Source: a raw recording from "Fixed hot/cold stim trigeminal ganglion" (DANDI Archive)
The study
Two-photon calcium imaging in larval zebrafish while flowing water is warmed and cooled in a fixed sequence, to study how neurons respond to heat and cold. The target is the trigeminal ganglion, which holds the head's somatosensory neurons; the study description also names the lateral hypothalamus.

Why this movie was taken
It is one of several planes (index 0) from fish 59, 6 days old, nac -/-; Elavl3-H2B:GCaMP6s, each with its own run; not chosen for what it shows. Nuclear GCaMP6s brightens as calcium rises. The file name says "vglut", possibly a second label. One grey panel, single optical plane aimed at the trigeminal ganglion; neighbouring brain and ganglia may be in view, and no structure is labelled. 0-1073 s, 198 frames, each averaging 13 raw frames (5.4 s), so brief events are blurred; 0.434 µm per pixel, field about 167 µm. Fixed contrast, gamma 0.75, light smoothing; no motion or bleaching correction. Sideways or depth shifts can mimic activity. Water (°C): 23.9 at 0 s, 20.3 at 89 s, 24.0 at 152 s, 27.5 at 177-206 s, about 30 at 228-317 s, 21.0 at 426 s, 19.5 at 510 s, 23.6-24.5 at 560-636 s, 28.8-29.4 at 676-742 s, 23.9 at 884 s, 19.5 at 980 s, 26.1 at 1042 s, 25.1 at 1061 s, 26.4 at the end.

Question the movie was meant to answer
Does nuclear calcium signal in cells of this plane change with water temperature, and if so, where and when?

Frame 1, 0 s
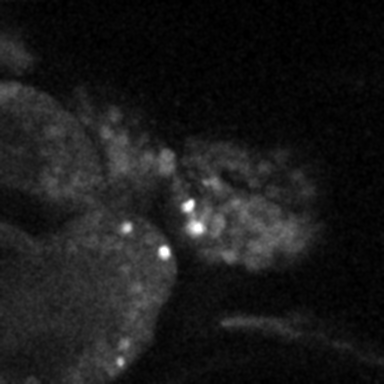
The cluster of loosely packed cells just outside the brain is probably the trigeminal ganglion, whose neurons send one axon branch into the skin of the head and another into the hindbrain. The two smooth, rounded masses beside it are probably brain regions, though nothing here is labelled. In trigeminal neurons generally, warmth, noxious heat or cooling opens temperature-sensitive channels, including TRP channels, in the skin endings; the resulting spikes let calcium in through voltage-gated channels. Some of that calcium reaches the nucleus, where H2B-anchored GCaMP6s reports it slowly, over seconds. The coming cooling and warming will test which cells follow heat, which follow cold, and whether they track the temperature itself or its change.

At 23.9 °C, most ganglion nuclei are dim and blend together, consistent with low resting calcium. Two compact cells on the ganglion's brain-facing edge are far brighter, as are a few scattered cells in the neighbouring brain, including one at its margin. They may be firing spontaneously, but strong reporter expression, unhealthy cells with persistently high calcium, or a second label would look the same. One frame cannot separate these, so brightness alone does not yet mean a temperature response; changes from this baseline will be the evidence.

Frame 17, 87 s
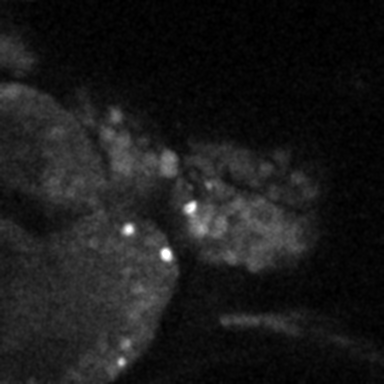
One cell at the ganglion's brain-facing edge loses most of its nuclear GCaMP6s signal over the first 87 s, but the loss starts before the water has really cooled. The lower of the two bright cells is already about a quarter dimmer by 43 s, when the water is still near 23.5 °C, and continues to fade smoothly while the temperature drops to about 20.3 °C. The upper one, a few micrometres away, stays bright. Closing of warmth-sensitive channels therefore explains this poorly; waning of calcium that was already high, or slow drift of the nucleus out of the plane, fits better. The ganglion does slide by about a micrometre over the same period.

A better candidate for a cold response appears in the chain of cells toward the brain, where one neuron brightens from about 76 s, as the water nears its coldest. The inner brain cell also brightens by roughly a fifth, more than the tissue around it, which could be cooling-related activity or the same drift. Ganglion nuclei otherwise stay dim, with no widespread cold response in this plane. Repetition in a later cooling would favour a thermal drive for both cells.

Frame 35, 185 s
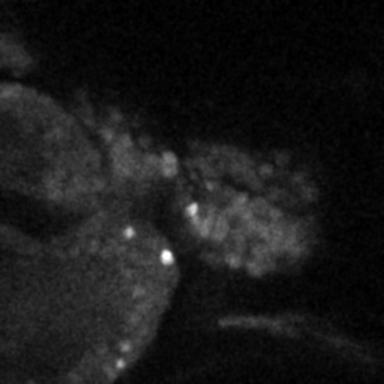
The ganglion shows its first, weak heat-period activity as the water rewarms past 25 °C. The neurons farthest from the brain brighten faintly together at about 158 s, near 25 °C, and again at 169-174 s, near 27 °C, then return to baseline by 180-185 s. In other work, zebrafish TRPV1 is heat-gated and mediates behavioural responses to about 28-35 °C [PMC8857925], so these small, shared rises may mark endings near threshold; the 30 °C period is a stronger test.

The faded neuron on the brain-facing edge does not recover, even above its starting temperature, which is further evidence that warmth was not driving it. Beside the upper bright cell, a slender cell flares briefly at about 98-108 s, soon after the cold minimum, and is dim again by 114-120 s; one event cannot be tied to rewarming.

The inner brain cell loses signal substantially, so its earlier rise in the cold could be cooling-related activity that warming removes. However, the upper bright ganglion cell dims too, and the tissue has shifted about a micrometre, so depth drift or bleaching could explain both. A small group at the ganglion's upper edge becomes slightly brighter from about 136 s and stays so, possibly a slow warming response.

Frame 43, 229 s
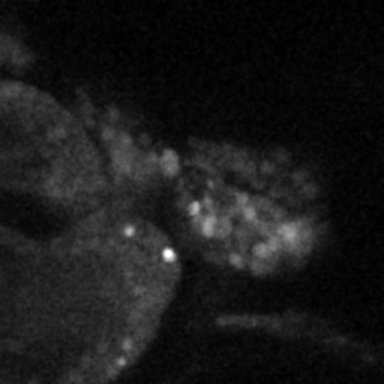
The ganglion now shows its first strong group activity, as a train of brief flares rather than one response. The cluster farthest from the brain brightens at 191 s, is back at baseline at 196 s, is strong at 202 s, weak at 207-212 s, strong again at 218 s, at baseline at 223 s, and flares once more at 229 s. The water meanwhile goes from its 27.5 °C plateau to about 30 °C. By 229 s the cluster is joined by neurons mid-ganglion and on the brain-facing side.

Shared nuclear calcium rises that clear within one or two 5.4 s frames fit short, synchronous bursts of spikes. The wider later flares suggest that hotter water recruits additional neurons, probably through heat-gated TRP channels. But two flares came and went at steady temperature, so the neurons do not simply report degrees; heat may open channels in shared skin, or may provoke struggles that excite touch endings. The quiet nuclei of the outer strip shift by no more than about 0.1 µm during the flares, and the bright brain cells hold steady, so depth shift is an unlikely cause. Persistence at 30 °C will help decide.

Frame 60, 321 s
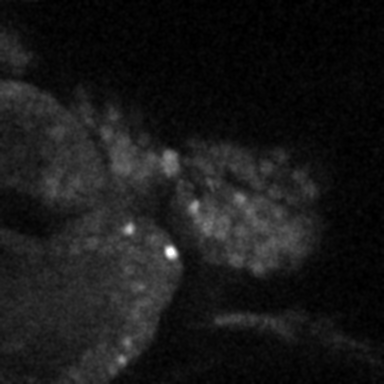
During the 30 °C period, the ganglion neurons fire in repeated bouts rather than holding a steady response. After 229 s the cluster farthest from the brain flares at 251, 261, 278, 289, 305 and weakly 316 s, each time for about one frame, with returns to or near baseline between. The intervals are mostly 10-17 s, although nothing in the water temperature changes on that scale. A neuron on the brain-facing side joins in, most clearly at 229 and 251 s, and mid-ganglion neurons join some bouts. Such shared timing suggests a common stimulus, because trigeminal neurons are not known to drive one another strongly. Heat may excite their skin endings in bursts, or provoke struggling that activates touch endings. Repeated tilts of the ganglion are a poor explanation, because neighbouring quiet nuclei stay in place to within about 0.1 µm while the active ones flare.

A slender cell beside the upper bright neuron behaves differently, brightening at about 229 s and staying visible to 316 s before fading at 321 s. It may be responding more steadily to heat, or drifting through the plane. The final quiet frame comes as the plateau ends, but it resembles the earlier lulls, so cooling has not yet been shown to silence the ganglion.

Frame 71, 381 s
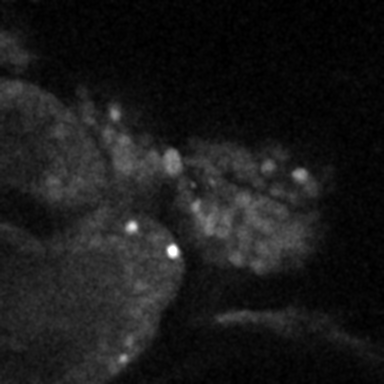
As the water begins to cool, the ganglion fires one last full heat-period bout and then falls quiet while a few other neurons become active. At 327 s, near 29 °C, the cluster farthest from the brain, the brain-facing neuron and the slender cell all flare together; a weak remnant is left at 332 s, and nothing follows from 338 to 381 s, a longer lull than any in the heat. That supports the idea that heat drives the bouts, directly or through struggling. Meanwhile, two neurons in the outer strip, beyond the dark cleft, emerge from about 340-350 s. The outermost climbs steadily to 381 s, while its neighbour rises less. A cell in the chain toward the brain, the one that brightened in the first cooling, joins from about 370 s.

This slow, selective build-up suggests sustained spiking during cooling, although this strip could belong to an adjoining sensory ganglion such as the anterior lateral line ganglion, which lies beside the trigeminal [PMC10423815]. The channel is uncertain, because teleosts have lost the mammalian cold sensor TRPM8; zebrafish TRPA1 can be gated by both heat and cold [PMC8857925].

The inner brain cell brightens again, as in the first cooling, and by more than the surrounding brain. Slight tissue drift remains an alternative, and the next cold plateau will test whether these cells follow cold or falling temperature.

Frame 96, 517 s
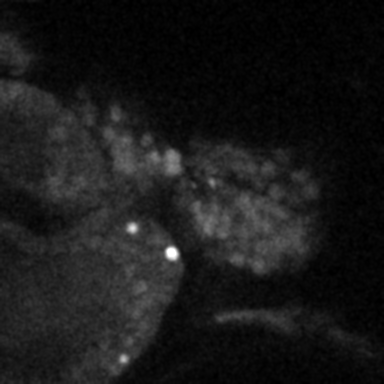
The cooling-responsive neurons fall silent one by one although the water is still getting colder, so most appear to signal falling temperature rather than cold itself. The outermost cell of the outer strip peaks near 409 s, dims by 425 s as cooling slows near 21 °C, and is close to baseline by 474 s. Its neighbour stays high from about 398 to 460 s and fades by 485-496 s. The cell in the chain toward the brain peaks around 419-430 s and stays clearly active to 496 s, near 19.7 °C, before dimming at 517 s, so it may be slower to adapt or closer to a true cold sensor. Other cells fire only briefly: a chain cell at its far end near 387 s, a strip neuron at the brain end near 409 s, and a group at the strip's outer edge near 441 s.

These staggered time courses suggest that each neuron adapts at its own rate, probably through channel inactivation or slowing spikes. Such a signal would tell the fish that its water is changing.

The main cluster remains quiet, further linking its bouts to heat. The upper bright neuron has sunk to its neighbours' level by about 425 s, probably through drift, and the small spot brightening in the cleft may be entering the plane. Staggered fading is harder to explain by a common shift, but a repeat cooling is needed.

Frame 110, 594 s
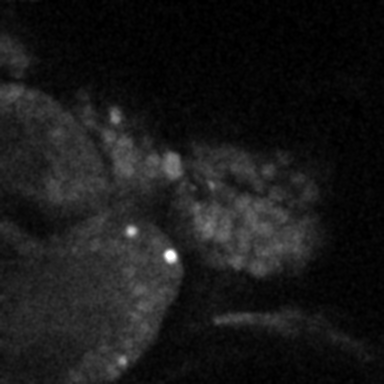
The main ganglion cluster stays quiet as the water rewarms from 19.5 to about 24 °C, so a rise in temperature alone is not enough to make it fire. The first rewarming through this range also left it silent, which fits heat-gated channels in the skin endings that need warmer water, although a reduced tendency to struggle would give the same result. The outer-strip neurons that responded to falling temperature also remain dim, as expected if their drive comes from cooling.

A different outer-strip neuron, at the outer margin, fires strongly at 572 s, is still bright at 577 s and is silent again by about 588 s, with the water nearly steady close to 23.7 °C. In the chain toward the brain, one cell near the far end is bright at 545-550 s and almost gone by 556 s, and the cell that followed the last cooling brightens again around 594 s. These look like isolated spike bursts, perhaps spontaneous or touch-driven; none is tied to a change in temperature, and the chain cell's second rise shows that it is not active only in cooling.

The inner brain cell dims modestly again on rewarming. That repeats its earlier pattern and favours cold-related activity, but the tissue has moved over a micrometre, so drift through depth remains possible.

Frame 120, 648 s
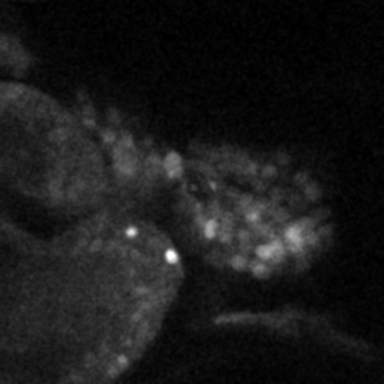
The main ganglion cluster fires again as the second warming starts, repeating the population response of the first heat period. Nuclear GCaMP6s is flat through 643 s, close to 25 °C; by 648 s the neurons farthest from the brain, one mid-ganglion and one on the brain-facing side brighten together. The same places responding again strengthens the link to heat, while the outer-strip cells that signalled cooling stay dim.

The water is at about 26 °C here, close to where the first faint flickers came in the first warming, so heat-gated channels in the skin endings may be opening as the temperature climbs. The abrupt, shared onset would also fit a struggle exciting touch endings, as would the earlier bouts at steady temperature. Movement of the ganglion is a weak explanation, since the quiet nuclei around the active ones keep their positions and brightness.

Before this warming, another cell near the far end of the chain is bright from 610 to 621 s, then gone by 632 s. It flares at nearly steady temperature, so its activity is probably spontaneous or touch-driven.

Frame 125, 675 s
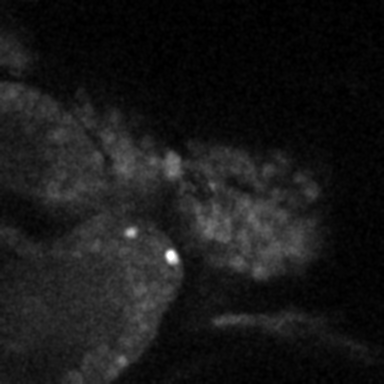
The ganglion's heat-period activity returns as a flicker rather than a sustained response, with successive flares weakening even though the water keeps warming to about 29 °C. The cluster farthest from the brain is strong at 648 s, near baseline at 654 s, about half as strong at 659 s, dim at 664 s, weaker again at 670 s and dim at 675 s. The brain-facing neuron barely rejoins after the first flare. Its fading could reflect desensitising heat-gated channels or weaker struggles driving touch endings; the cluster is not simply reporting temperature.

The roughly 11 s rhythm repeats the pattern of the first heat period. Each flare collapses almost completely within one 5.4 s frame, which nuclear GCaMP6s can do after a short burst: in other zebrafish work its decay was modelled at about 2 s [PMC7694941], and lone strip and chain neurons here also lose much of their signal in a frame. The bright far edge seems to reach outward in each flare, but quiet nuclei nearby do not move with it, so the edge probably advances because peripheral neurons light up, not because the ganglion rocks. The inner brain cell dims again with warming, as before.

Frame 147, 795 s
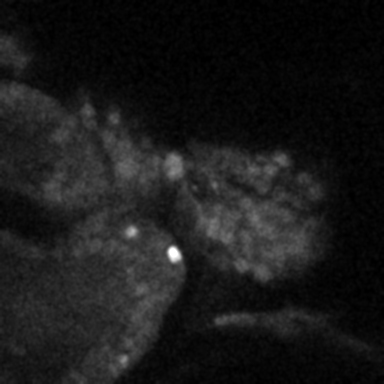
The main ganglion cluster keeps flickering through the 29 °C plateau, more weakly than at its onset, and falls quiet as the water starts to cool. It flares at about 686, 719 and 746 s, each at roughly a third to a half of the 648 s strength, and shows nothing clear from 752 to 790 s. That fits desensitising heat channels or fewer struggles, followed by loss of the heat that drives them. Single ganglion cells fire separately, such as one near the lower side at 735 s.

Outside the main cluster, activity returns as the water leaves its plateau. A neuron bordering the cleft flares at 784 s, and by 795 s several strip cells are modestly brighter, most clearly near the outer edge. The water is still near 27-28 °C, so falling temperature looks a better trigger than cold itself, as in the second cooling. Two cells at the far end of the chain also brighten from about 763-773 s, one of them strongly at 784 s. They appear alongside the strip this time, rather than after it.

The strip's rises are small at 795 s, so slow depth drift could contribute. The inner brain cell has not brightened, so its proposed cold response awaits colder water.

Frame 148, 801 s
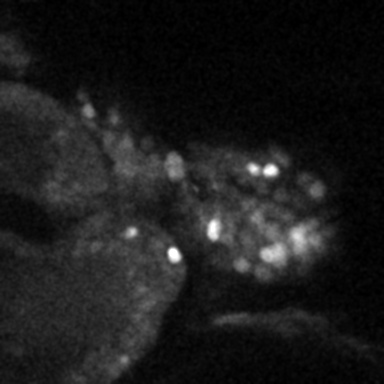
The ganglion fires its broadest burst so far, and it does so as the water cools through about 27 °C. Within one 5.4 s frame, nuclear GCaMP6s jumps in the neurons farthest from the brain to about twice their strongest earlier flare, and in one brain-facing neuron and two adjoining outer-strip neurons, with a weaker rise in another strip cell. One of the strip pair is the neuron that followed the cooling after the first heat period. Cells linked to heating and to cooling now light up together, which points to a shared trigger such as a struggle or touch exciting many skin endings, rather than to temperature alone. The water is still warm enough for the main cluster's heat channels, so heat may have primed it, but the falling temperature cannot by itself explain the jump.

Most quiet nuclei keep their brightness, and the tissue moves by no more than about 0.2 µm, so selective calcium entry is much likelier than a tilt of the ganglion through the plane.

The outermost strip cell, prominent at 795 s, is dimmer now, which weakens my claim of a repeated cooling response there.

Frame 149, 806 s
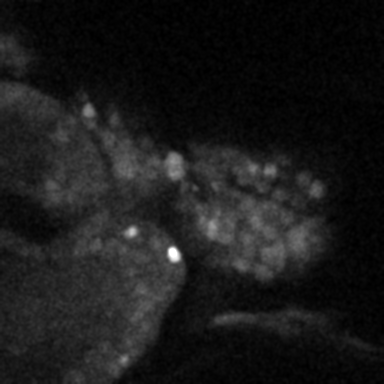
The ganglion's broad burst ends within one 5.4 s frame, so whatever drove it was brief and did not track the slowly changing water. Nuclear GCaMP6s collapses together in the neurons farthest from the brain, the brain-facing neuron and the two adjoining outer-strip neurons, leaving about a fifth of the rise. This shared stop fits a short struggle or touch better than a temperature response. The faint remainder in the strip pair and the brain-facing neuron is probably calcium not yet cleared; a fall of this speed is what nuclear GCaMP6s shows after a short burst, with a decay of about 2 s in other zebrafish work [PMC7694941].

Quiet nuclei between the active ones look plainer once their bright neighbours fade, but their own signal hardly changes from before the burst to after it. The neurons therefore switched on and off in place, rather than being carried in and out of the plane.

One cell near the strip's outer end holds its moderate signal throughout, which may reflect a slower cooling response.

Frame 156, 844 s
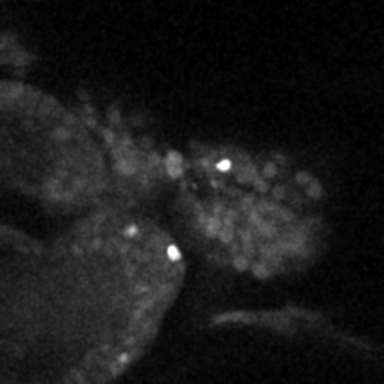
Individual neurons now fire one at a time while the main ganglion cluster stays quiet, as the water probably continues cooling toward 24 °C. The cell near the far end of the chain toward the brain flares at 817 s and fades by 833 s. At 828 s two outer-strip neurons brighten: the one bordering the cleft is nearly back to baseline by 833 s, but the one nearer the brain dims only partly, then climbs to become the strip's brightest cell at 844 s. Its dip and rebound suggest renewed spiking, with nuclear calcium building up faster than it clears.

Neighbouring nuclei hold their shape and brightness, so tilt explains this poorly. Falling temperature may drive the sustained cell, but it does not appear to be one of the outermost neurons that marked the first cooling, so this is not a clean repeat.

The moderate signal at the strip's outer end fades by about 817 s, weakening my suggestion of a slow cooling response there. The inner brain cell has not brightened.

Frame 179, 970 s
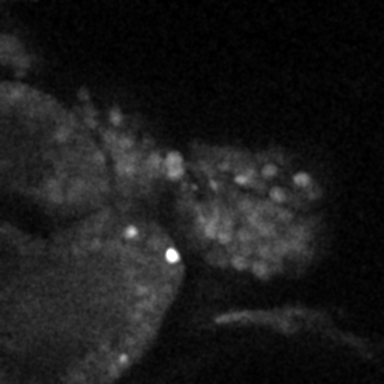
The outer strip becomes active again as the water cools from about 24 to below 20 °C, and some of the same neurons that marked the previous long cooling respond, so the cooling response now repeats convincingly. Activity first passes between neighbours: as the sustained cell of 844 s dies away, the adjoining mid-strip pair and the cell by the cleft brighten at 850-861 s and are mostly silent by 871 s. A neuron near the strip's outer end, in the same place as the outermost cell of the previous cooling, then rises from about 877 s, peaks at 915 s and remains raised at 970 s. A neuron beside the cleft builds from about 899 s to a peak near 959 s, another farther out joins from about 942 s, and one nearer the brain flares around 942 s. This staggered recruitment suggests individual thresholds or adaptation rates. The main cluster stays quiet, so a shared struggle or tilt explains it poorly.

In the chain toward the brain, the far-end cell peaks near 877 s and is dim by about 910 s; the cell active in both earlier coolings rises from about 890 s and is strongest around 926 s.

The inner brain cell brightens only slightly this time, and about half of that rise is shared by the surrounding brain, so its case for cold-related activity is weaker than before.

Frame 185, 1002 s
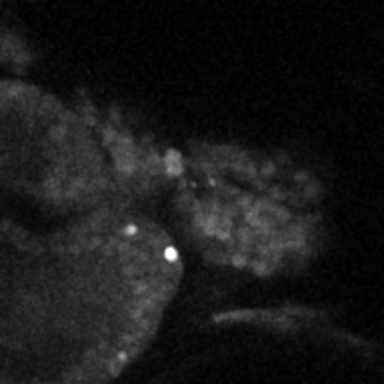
The outer-strip neurons fall silent together at about the time the water passes its coldest point, 19.5 °C near 980 s, and starts to rewarm. Before that, the strip neuron nearer the brain that flared near 942 s fires again at 975-980 s and fades by 991-997 s. The four other active neurons hold their nuclear GCaMP6s signal to about 980 s, dim at 986-991 s and are near baseline by 997 s. A decline over 10-15 s fits spiking that stops while nuclear calcium clears.

The previous long cooling ended differently: it slowed near 21 °C and the neurons dropped out one by one. This time they stayed active until the cooling ended, which again favours sensitivity to falling temperature, though loss of a cold stimulus would look similar here.

The main cluster stays quiet. The tissue shifts by less than a micrometre, and some silenced nuclei remain faintly visible in place, so drift alone is unlikely. The inner brain cell dims slightly by 1002 s, as in earlier rewarmings.

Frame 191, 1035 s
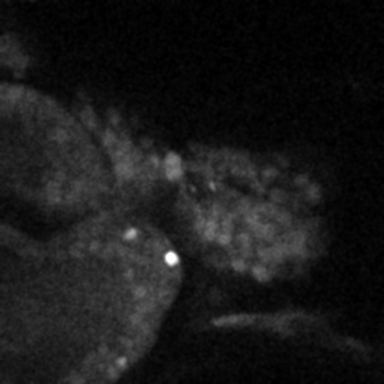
The ganglion stays nearly quiet as the water rewarms from its 19.5 °C low to about 26 °C. The main cluster shows at most a faint rise near 1019 s, at about 25 °C, and is flat at 1029-1035 s. In the second warming it fired strongly at about 26 °C, so the same temperature is not always enough. Heat-gated skin channels may need more warmth this late in the run because they have desensitised, or the fish may be struggling less.

The outer-strip neurons remain near baseline, with their nuclei still faintly visible, so their silence looks like lost drive rather than loss from the plane. Staying off while the water warms is what falling-temperature sensors should do, although cells driven by cold itself would do the same.

The inner brain cell is dimmer from 1008 s, a third loss of signal on rewarming. But it also becomes broader and elongated as the tissue moves nearly 2 µm, so some of this dimming is probably drift through depth, and it adds little to the case for cold-related activity.

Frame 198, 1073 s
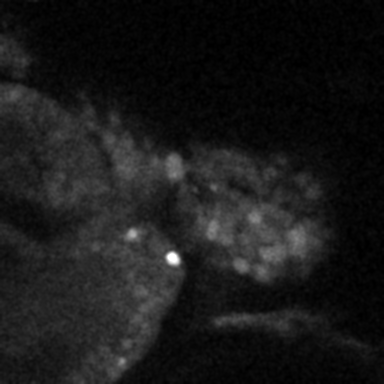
The main ganglion cluster fires again in the last frame, the third warming to bring a population flare. Nuclear GCaMP6s is flat through 1068 s; at 1073 s the cells farthest from the brain, one mid-ganglion, one brain-facing and one on the lower edge brighten together. The outer-strip neurons, active during cooling, stay dim. That split differs from the mixed burst at 801 s and favours a drive particular to these cells, probably heat-gated channels in their skin endings.

The flare comes as the water climbs from a dip at 25.1 °C to 26.4 °C, its warmest since the last cooling. Yet the cluster was silent at 26.1 °C near 1042 s and had fired at about 26 °C in the second warming, so one fixed threshold fits poorly. The renewed rise may matter, desensitisation may have raised the threshold, or a struggle may have excited touch endings.

The same cells respond as in the earlier flares, against a quiet background that keeps its place, so drift is a weak explanation. With no later frame, the flare's duration is unknown. Across the run, the ganglion's heat link is repeated but intermittent: every clear flare came in water above about 25 °C.

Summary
Trigeminal neurons carry skin signals, including temperature, from the head to the hindbrain, and nuclear GCaMP6s reports the calcium that follows their spikes. In the cluster that is probably the trigeminal ganglion, most nuclei stay dim through the first cooling. The main cluster flickers faintly from 158 s, near 25 °C, then flares every 10-20 s or so from 191 to 327 s. It flares again, weakening, from 648 to 746 s in the second warming, and at 1073 s in the third.

Neurons in the outer strip, possibly the adjoining anterior lateral line ganglion, do roughly the opposite. They brighten in the second cooling from about 340 s and drop out one by one by about 496 s. In the last cooling, strip neurons, including some of the same ones, are active from 784 s and mostly from 877 s, and fall silent together by 997 s. A chain neuron brightens in all three coolings. At 801 s both groups fire in one brief burst, probably from a struggle or touch. The plane drifts slowly throughout.

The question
Yes, though intermittently. All 18 clear main-cluster flares come in water of about 25 °C or more, and none in the cooler half of the run. Strip neurons are active mainly while the water cools (340-496 and 877-997 s). Two other planes of this fish and one of another fish show the same split: all but two of 46 flares were in warm water, and strip cells fired in the coolings, including the first.

The flares come and go at steady temperature, and the cluster was silent at 26.1 °C near 1042 s. Quiet nuclei stay in place while active ones flare, so tilt does not explain them. Struggling was not recorded, so direct thermal drive is likely but not proven.

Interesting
1. The main cluster fires in brief shared bouts during sustained heat. Heat may provoke struggles that excite touch endings, or skin channels may drive synchronous bursts. I am confident of the bouts and their link to warmth, unsure of the cause. Recording tail movement, or repeating after paralysis, would separate these.

2. Outer-strip neurons drop out one by one as the second cooling slows near 21 °C, but together when the last cooling ends. They may sense falling temperature and adapt at individual rates, without TRPM8, which teleosts have lost [PMC8857925]. Confidence is moderate. Cooling steps of different speeds, held at several temperatures, would test it; an anatomical marker would identify the strip.

3. Two very bright ganglion cells at 0 s disappear from view, the lower mostly by 87 s, starting before the water cools, and the upper by about 425 s. They may be neurons discharging after handling, or unhealthy cells with high calcium, but leaving the plane is likelier. Confidence is low. Volumetric imaging with a stable red nuclear marker would decide.

